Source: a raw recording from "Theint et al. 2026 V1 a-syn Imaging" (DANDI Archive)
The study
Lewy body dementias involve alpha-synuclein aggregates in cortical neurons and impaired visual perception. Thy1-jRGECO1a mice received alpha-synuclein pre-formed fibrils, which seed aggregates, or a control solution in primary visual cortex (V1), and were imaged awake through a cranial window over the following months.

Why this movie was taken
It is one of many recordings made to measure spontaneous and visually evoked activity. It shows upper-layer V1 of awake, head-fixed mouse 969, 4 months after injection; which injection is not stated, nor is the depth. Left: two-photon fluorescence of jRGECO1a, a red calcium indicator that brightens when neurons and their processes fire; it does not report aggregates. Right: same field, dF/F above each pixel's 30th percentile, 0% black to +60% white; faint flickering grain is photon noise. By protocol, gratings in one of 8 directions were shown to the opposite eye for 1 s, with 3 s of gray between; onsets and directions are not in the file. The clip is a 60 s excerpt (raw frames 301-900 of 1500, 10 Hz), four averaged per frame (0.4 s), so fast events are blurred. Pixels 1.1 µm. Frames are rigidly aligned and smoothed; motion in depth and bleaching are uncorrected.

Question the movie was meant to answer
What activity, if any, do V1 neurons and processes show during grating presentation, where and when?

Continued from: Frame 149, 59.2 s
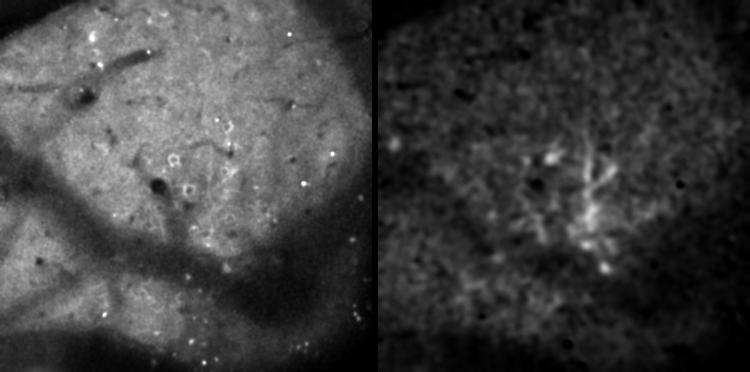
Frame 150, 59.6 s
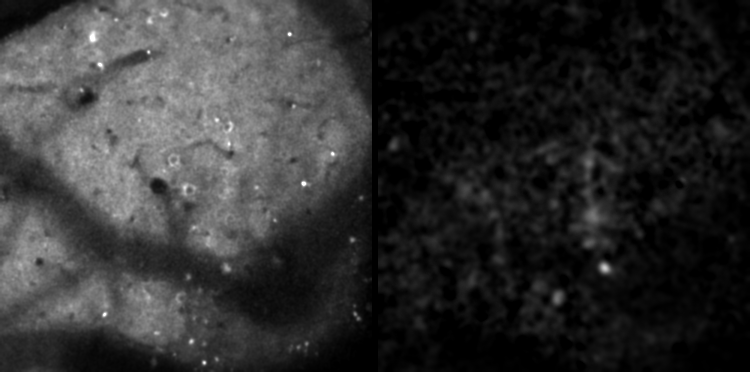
Shared activity falls sharply within 0.4 s, and V1 ends the excerpt with only a little signal left. Neuropil calcium drops from about 11% to 3%, still above the low at 58.8 s, and the forked process loses its side branch, leaving a faint trunk and a diffuse patch at its lower end. That remnant is probably calcium still being cleared from a dendrite. The speed needs no movement to explain it, because in other Thy1-jRGECO1a mice the sensor signal halved within about 110-180 ms [PMC6181368]. The streaks and curved structures fade from fluorescence along with their calcium signal, though some return of the tissue in depth is possible.

The neuron near the penetrating vessel also falls most of the way to baseline, its ring still visible but dimmer, as expected if its firing has stopped and calcium is being cleared.

The compact spot at the large vessel's edge stays bright while the tree fades, and another spot rises beyond the vessel. Local activity or depth change could explain either, and neither alone shows grating locking.

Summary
Excitatory neurons in this patch of V1 sit among dendrites and axons. jRGECO1a brightens as spikes, and in dendrites also synaptic input, let calcium in, then dims as calcium is cleared, halving within about 110-180 ms in other Thy1-jRGECO1a mice [PMC6181368].

Somatic activity was sparse and brief, and a few neurons were active repeatedly. One branched neuron exceeded the display limit at 7.6 and 36.0 s and was raised at 15.2, 17.6, 24.0 and 39.2 s. One ring-shaped neuron near the penetrating vessel was bright at 3.2, 10.8, 26.4, 46.0 and 59.2 s, and another at 47.2 s. The 47.2 s event is the best evidence of firing, because that ring was already in focus and much of the neuropil was at or below baseline.

Broad neuropil rises, including those at 3.6, 7.6, 12.4, 17.2-18.4, 36.0 and 59.2 s, alternated with lows such as 11.6, 23.2, 27.2 and 35.2 s. Their rapid ends are within the sensor's speed. Bright steady puncta did not scale with the rises, so most of this is probably calcium rather than image brightness, although depth movement remains uncorrected.

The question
Partly. V1 shows brief calcium signals in scattered somata, probable dendrites and compact spots, plus broad neuropil rises. The 47.2 s frame shows local firing best; 36.0 s shows it with shared activity.

A link to the gratings is likely for the shared signal but not proven. Over the excerpt the neuropil carries a 4.0 s rhythm matching the grating cycle, about 4% higher for most of each cycle than in its low part. Another grating recording from this mouse has this rhythm; its black-screen recording does not. However, some steady puncta follow the same 4 s cycle, so movement tied to the gratings may contribute. Individual peaks do not keep one delay. Without stimulus times, onset delay, direction tuning and response reliability cannot be judged. Nor can one mouse of unstated treatment show an effect of fibrils.

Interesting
1. The ring-shaped neuron near the penetrating vessel brightened mostly in one part of the 4 s cycle, but not in every cycle. It may be driven by some grating directions only. Low to moderate confidence, because steady puncta share that timing. Test: align to stimulus times and directions with a calcium-insensitive reference.

2. A forked process lit up at 7.2 and again at 59.2 s with the same trunk, 52 s or thirteen cycles apart. It may be one dendrite driven twice, or tissue returning to the same depth. Moderately confident that it is the same structure, not of the cause. Test: match frames to a z-stack and record running and pupil.

3. Some somata brightened while the neuropil was low (15.2, 26.4, 47.2 s). Local recruitment may be partly independent of shared input. Moderately confident at 47.2 s, less elsewhere. Test: volumetric imaging comparing soma and neuropil across repeated gratings.

